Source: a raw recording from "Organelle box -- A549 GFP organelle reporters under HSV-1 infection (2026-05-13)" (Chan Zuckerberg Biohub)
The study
Live A549 human lung adenocarcinoma cells, each well carrying one GFP-tagged organelle marker, were left uninfected or infected with mCherry-tagged herpes simplex virus 1 (HSV-1) at MOI 3 and imaged every 3 h on a spinning-disk confocal.

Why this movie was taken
It is one of 9 uninfected control fields (well D3) for the COG8 marker, to be compared with 15 infected fields (well C3). Nobody chose it for what it shows. Four panels show one field: top left, GFP-COG8 (Golgi marker; maximum projection, which may not span the cells' whole depth); top right, label-free phase computed from brightfield, one plane; bottom left, the virus's mCherry channel, one plane (no virus was added here); bottom right, Hoechst (DNA), one plane. There are 8 frames, at 0, 3, 6, 9, 12, 15, 18 and 21 h after virus was added to the infected wells; 0.352 µm per pixel. Contrast is fixed, with gamma 0.7 for fluorescence, and the brightest parts can saturate. Bleaching, drift and focus are uncorrected. Cells can move, divide or detach unseen between frames. Fields of one well may overlap and are not independent replicates.

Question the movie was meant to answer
Without virus, do the COG8-marked Golgi, the nuclei and the cell layer change over 21 h, and if so how?

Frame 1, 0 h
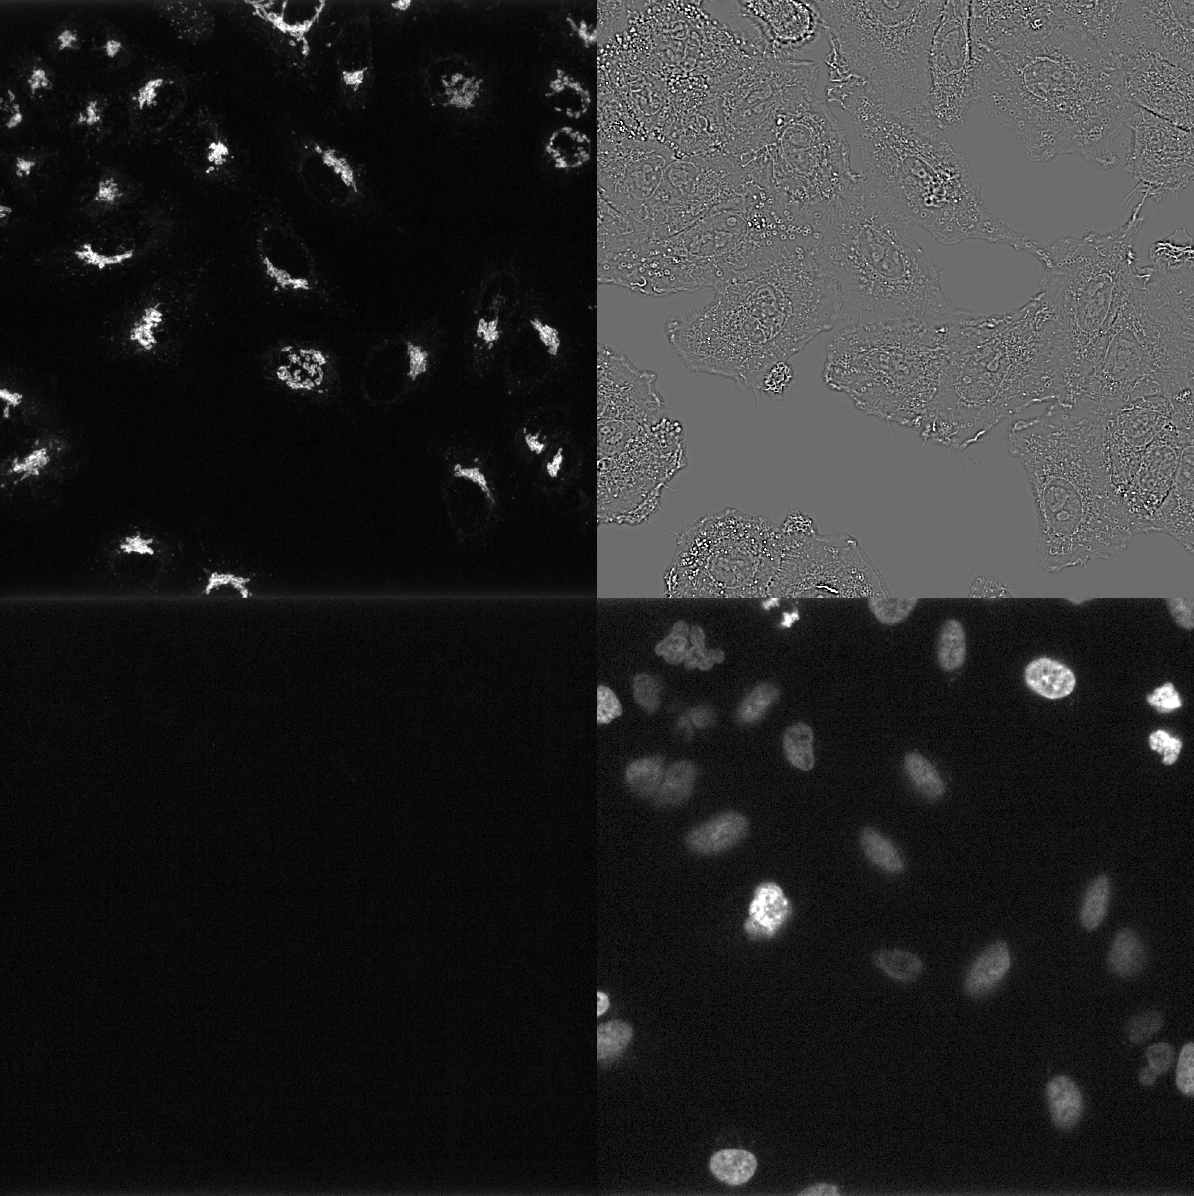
These A549 cells carry a GFP tag on COG8, a subunit of the conserved oligomeric Golgi complex. This complex sits on Golgi membranes and tethers vesicles that recycle glycosylation enzymes backward between cisternae, so the tag reports both where the Golgi is and whether this tether stays on it. In interphase mammalian cells, dynein gathers Golgi stacks along microtubules into a ribbon beside the nucleus; in mitosis the ribbon disperses and then reassembles. This uninfected field shows how much the Golgi, nuclei and cell layer change on their own, the baseline for judging HSV-1 effects.

At 0 h most cells look like spread interphase cells: COG8 marks compact clumps or crescents against one side of the nucleus, with only faint signal elsewhere. At the top edge, one rounded cell, only partly in view, holds intensely condensed chromatin and only faint, dispersed COG8 puncta, so it is the best candidate for mitosis here. One central cell has Golgi fragments spread across its nuclear area, possibly lying above or below the nucleus in the projection. Two neighbours at the right edge have small, bright, lumpy nuclei ringed by COG8 patches, perhaps daughters just out of mitosis, though dying cells can also condense DNA. Several other nuclei are lobed, and Hoechst brightness varies with DNA content, compaction, dye uptake and focus, which is softest now. The layer is subconfluent, with thin edges facing open substrate over about a quarter of the field, and no mCherry signal is evident, as expected without virus.

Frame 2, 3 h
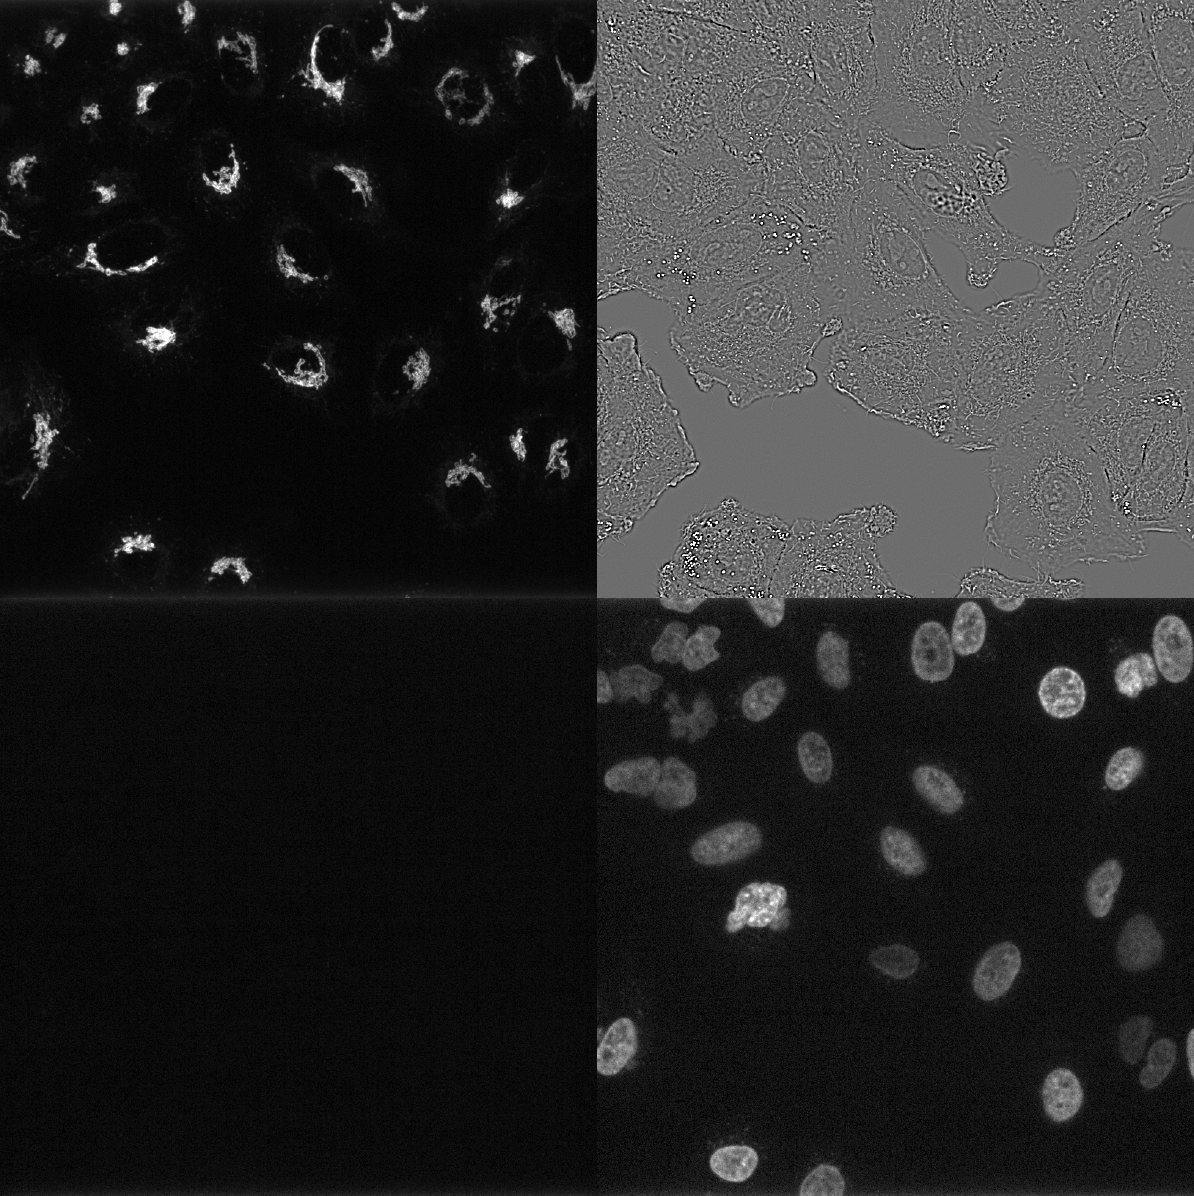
The two right-edge neighbours have probably finished leaving mitosis: their small, condensed nuclei appear to have become larger and dimmer, one a smooth oval and the other still lobed, while COG8 has gathered from scattered patches into one compact clump per cell. That recovery argues against the dying-cell alternative, although matching them across 3 h is an inference. A rounded top-edge cell with condensed DNA and only faint, dispersed COG8 puncta is gone, and spread cells with ordinary nuclei and Golgi now lie there. It may have divided, but the division was not captured.

In the central cell, the Golgi has drawn largely into an arc along one side of the nucleus, perhaps by dynein-driven clustering. Other Golgi changed shape, some lengthening around the nucleus, yet stayed juxtanuclear and COG8-positive. The very bright, lobed nucleus persists in a spread cell with a compact Golgi, so lobing alone does not signal death here. Cells have extended into the upper gaps, suggesting continued spreading and migration. Sharper chromatin elsewhere may reflect focus.

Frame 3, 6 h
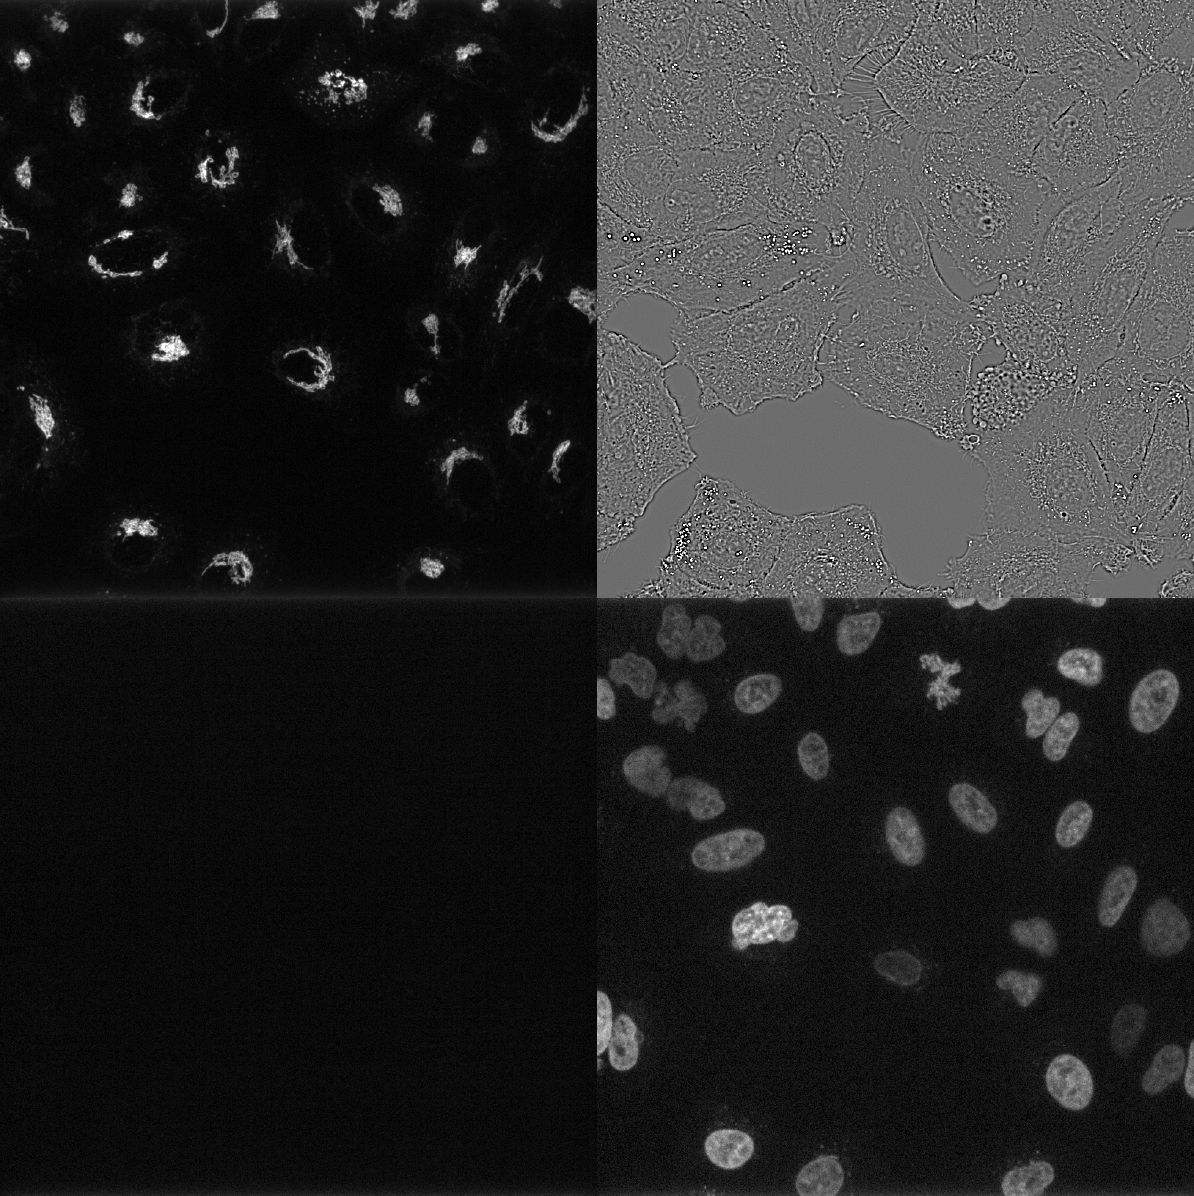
The layer is cycling through division, and the Golgi is being taken apart and rebuilt with it. Near the top, one cell has entered mitosis: its chromatin is condensed into thread-like chromosomes with no nuclear outline, resembling prometaphase. Its COG8 has broken from a long juxtanuclear arc into blobs and scattered puncta, probably because mitotic kinases unlink the stacks and vesiculate them. Fine retraction fibres along its border suggest it is pulling inward.

Two other cells have probably divided unseen. At 3 h, one had a rounded, coarsely textured nucleus ringed by Golgi fragments, in hindsight likely late G2 or prophase; an adjacent pair of smaller nuclei now lies there. Below, a large oval nucleus has been replaced by two small lobed ones. Each daughter already has a compact COG8 clump, so the Golgi reassembles within 3 h.

One left-hand interphase Golgi now encircles its nucleus in pieces, so fragmentation need not mean mitosis. Cells have nearly closed the upper-right gap; mCherry remains absent.

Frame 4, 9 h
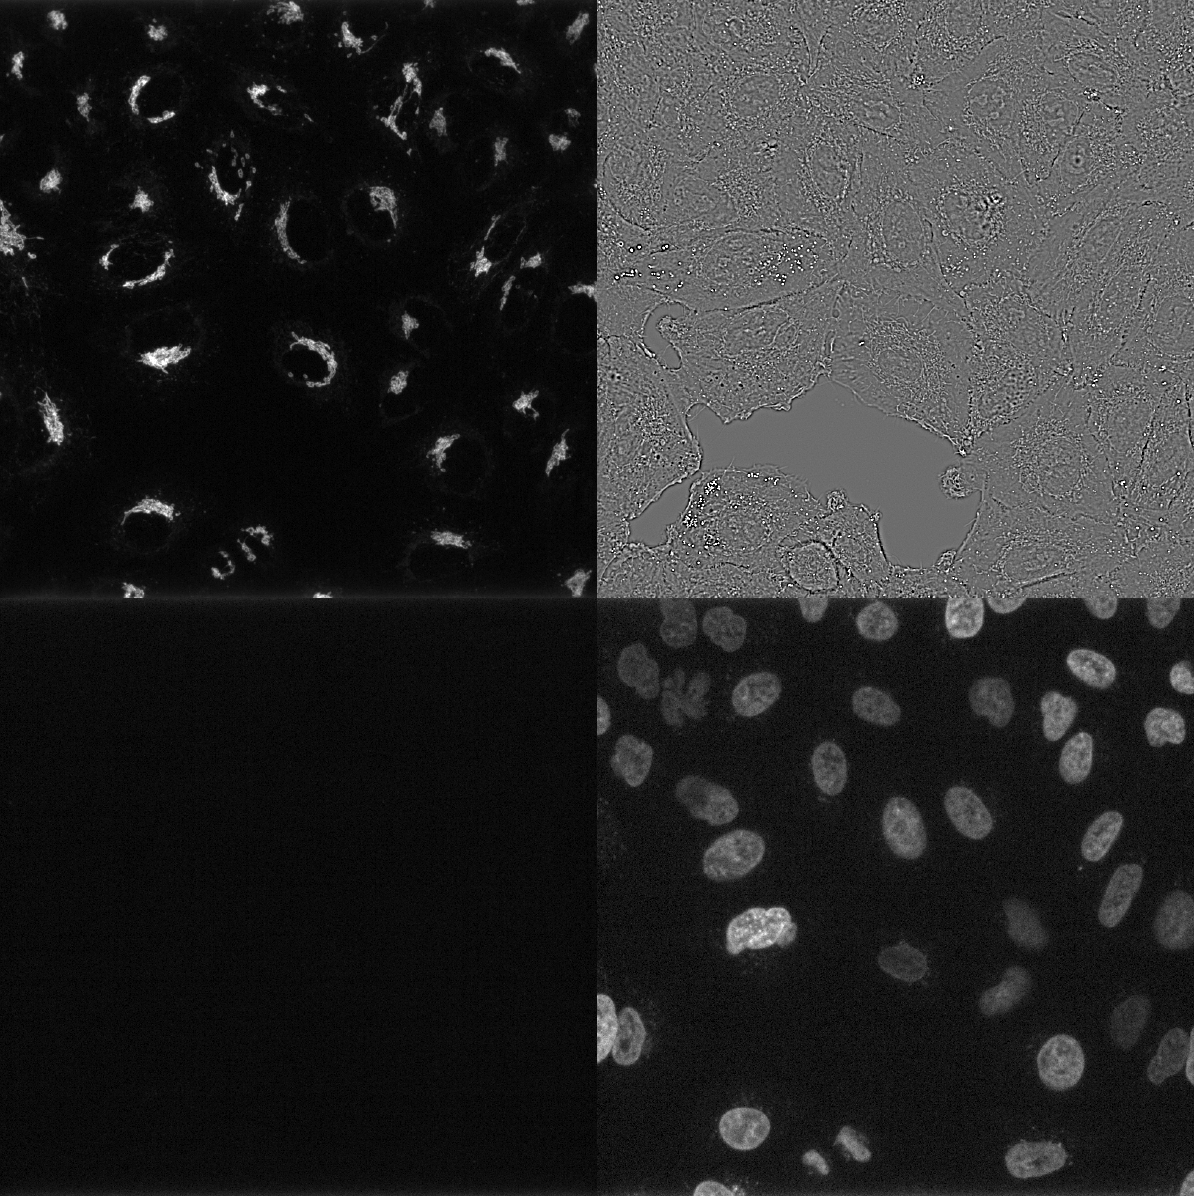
The mitotic cell near the top has probably finished dividing: two smaller, interphase-looking nuclei now lie there in spread cells, each beside a COG8-positive Golgi. Both Golgi are still drawn out into strips and pieces, so the ribbon may still be consolidating. At the upper right, two small nuclei with compact Golgi replace the single large nucleus with a long Golgi arc, probably another unseen division.

At the bottom edge, one nucleus has given way to two small, condensed chromatin masses in a late anaphase or telophase arrangement. COG8 already forms several bright clusters around them, consistent with Golgi clusters re-forming before nuclei expand; other mammalian cells can build two such clusters per daughter before merging them.

The lobed daughters seen at 6 h now have longer, smoother nuclei, and the coarse, rounded lower one has flattened. The left-hand Golgi stays split around its interphase nucleus, so this arrangement can last hours. Cell edges continue narrowing the gaps; mCherry remains absent.

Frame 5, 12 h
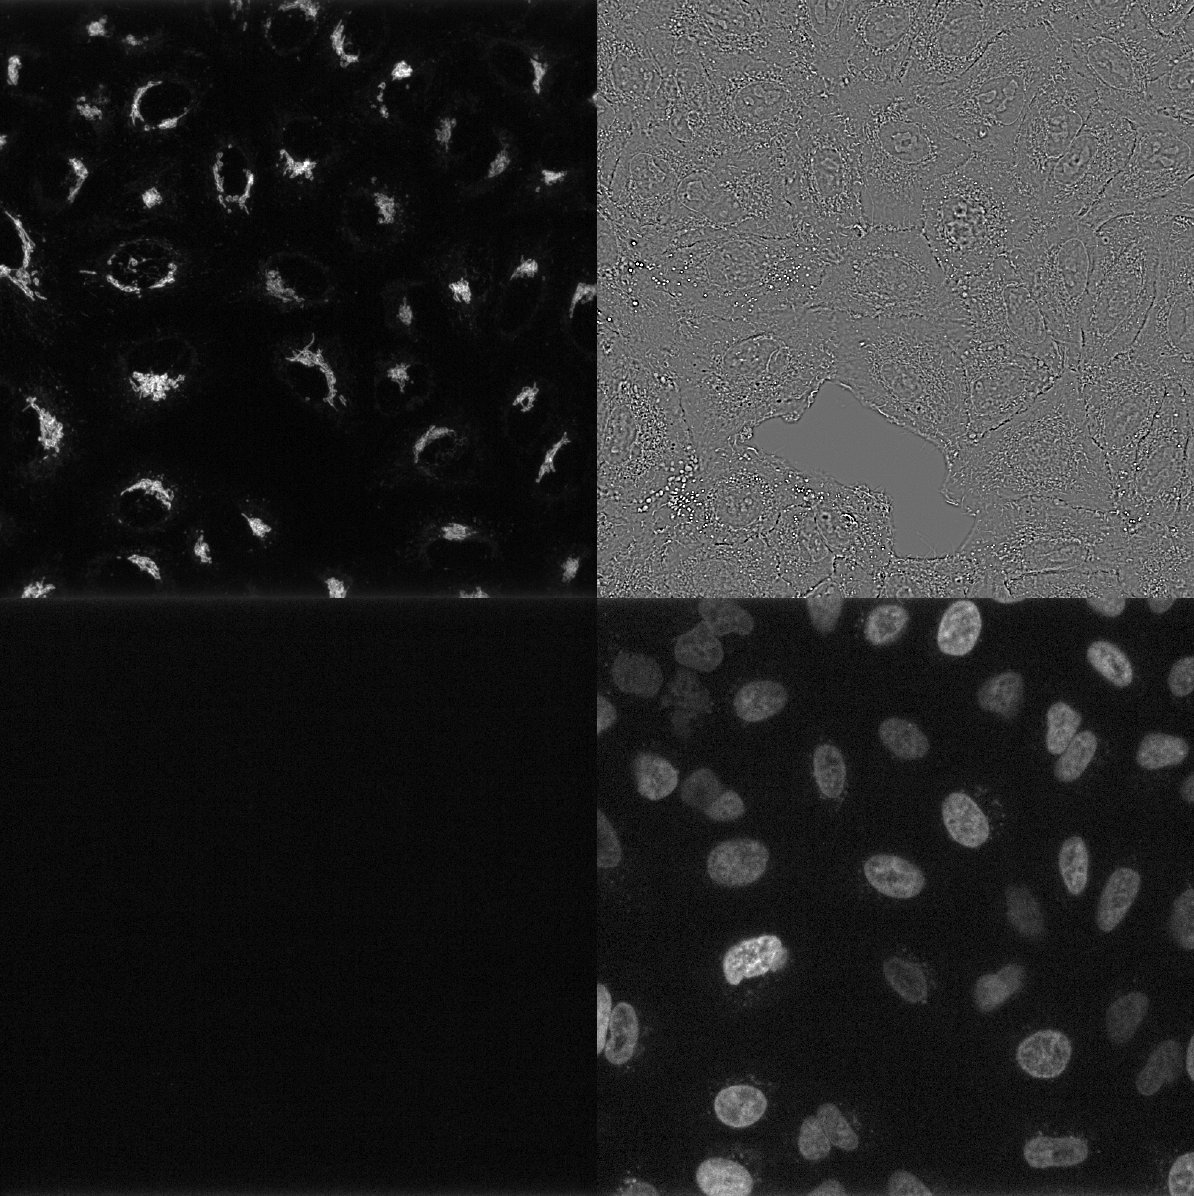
The lower dividing cell has probably finished exiting mitosis: two smooth, larger, decondensed nuclei lie side by side, and the several COG8 clusters have become one compact clump per daughter, on opposite outer sides of the pair. This supports Golgi clusters merging within 3 h, probably as microtubules re-form around each centrosome. No clear mitotic figure is visible now.

Interphase Golgi keep remodelling too. The left-hand Golgi has come further apart: besides pieces around the nucleus, fine COG8 strands now cross the nuclear area, and the nucleus has rounded up. In other mammalian cells the ribbon must be unlinked in G2 before mitosis can begin (PMC9263219), so this cell may be approaching division. Near the right edge, two drawn-out Golgi have gathered into clumps, while a central one has opened from a ring into a branching arc. At upper left, a dim, petal-like nucleus has stayed lobed since 3 h, favouring stable misshaping over mitosis. A nearby bipartite nucleus now looks like two overlapping ones with a single clear COG8 clump, perhaps a binucleate cell.

Central nuclei have shifted toward the remaining gap, now about 4% of the field, and its left side has closed, suggesting migration and spreading contribute. mCherry remains absent.

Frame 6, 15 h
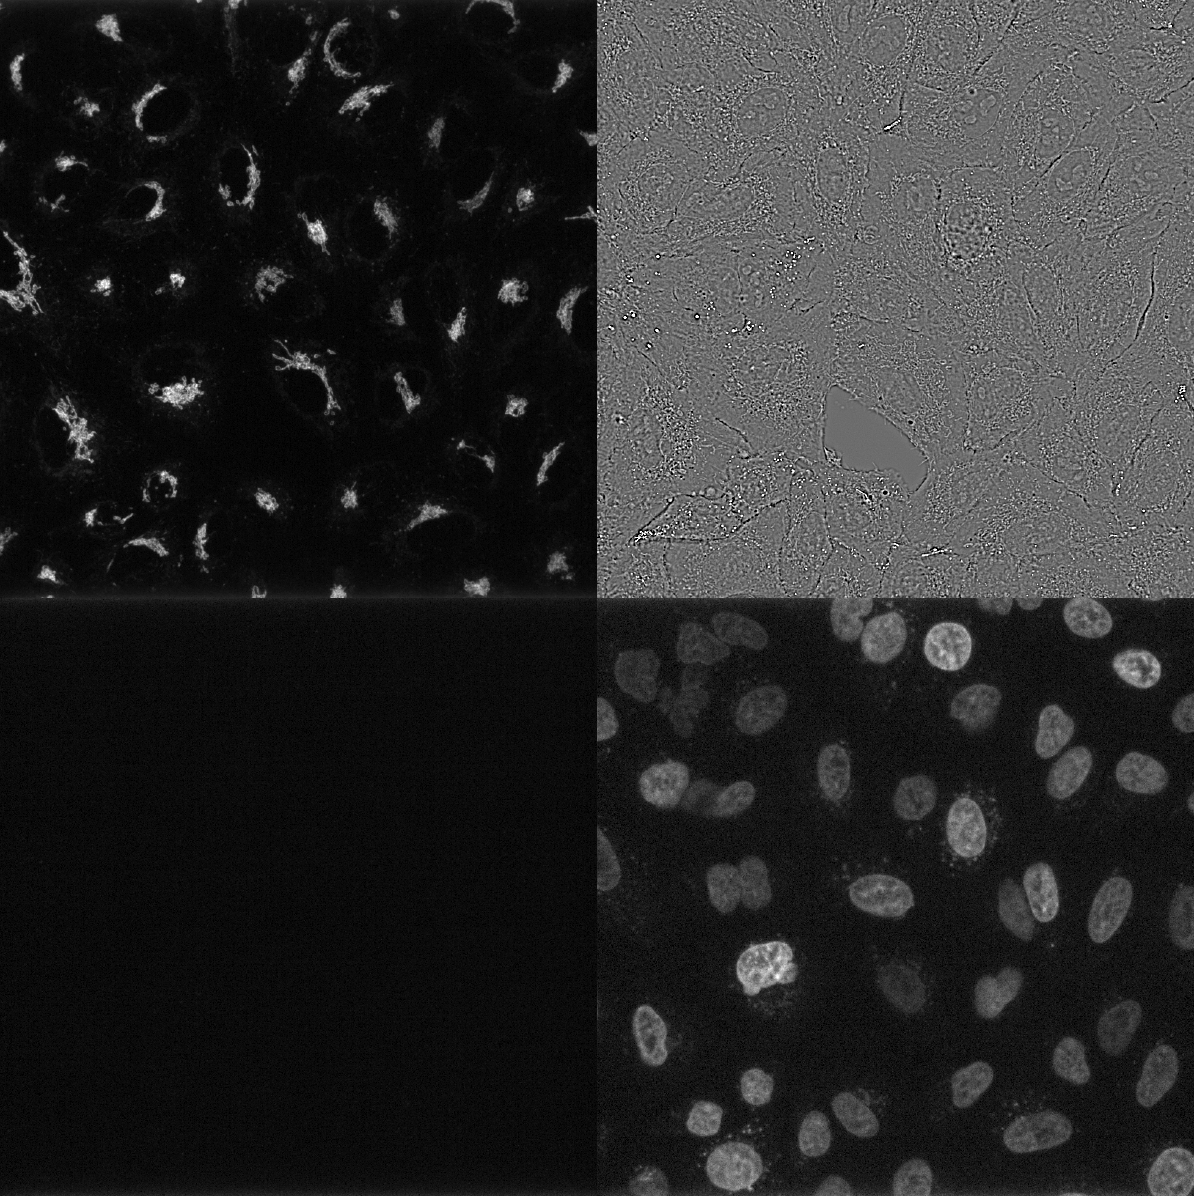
Division dominates this interval, with three cells probably completing mitosis unseen. The left-hand cell whose Golgi had encircled its nucleus since 6 h is replaced by two smaller, dimmer, touching nuclei with a compact COG8 clump on each outer side. Its split Golgi was therefore still compatible with division; 6 h seems long for pre-mitotic unlinking alone, so G2 may explain only the end of it. Right of the gap, a large round nucleus has given way to two separated ones, one with a compact Golgi and the other with a short strip. At lower left, two small, round nuclei still carry rings and pieces of COG8, suggesting a more recent mitotic exit.

The upper-left two-nucleus cell still has one clear Golgi, favouring binucleation. Its left neighbour's Golgi has split around its nucleus, perhaps approaching mitosis. The bright lobed nucleus persists. The last gap has shrunk sharply as the layer approaches confluence; mCherry remains absent.

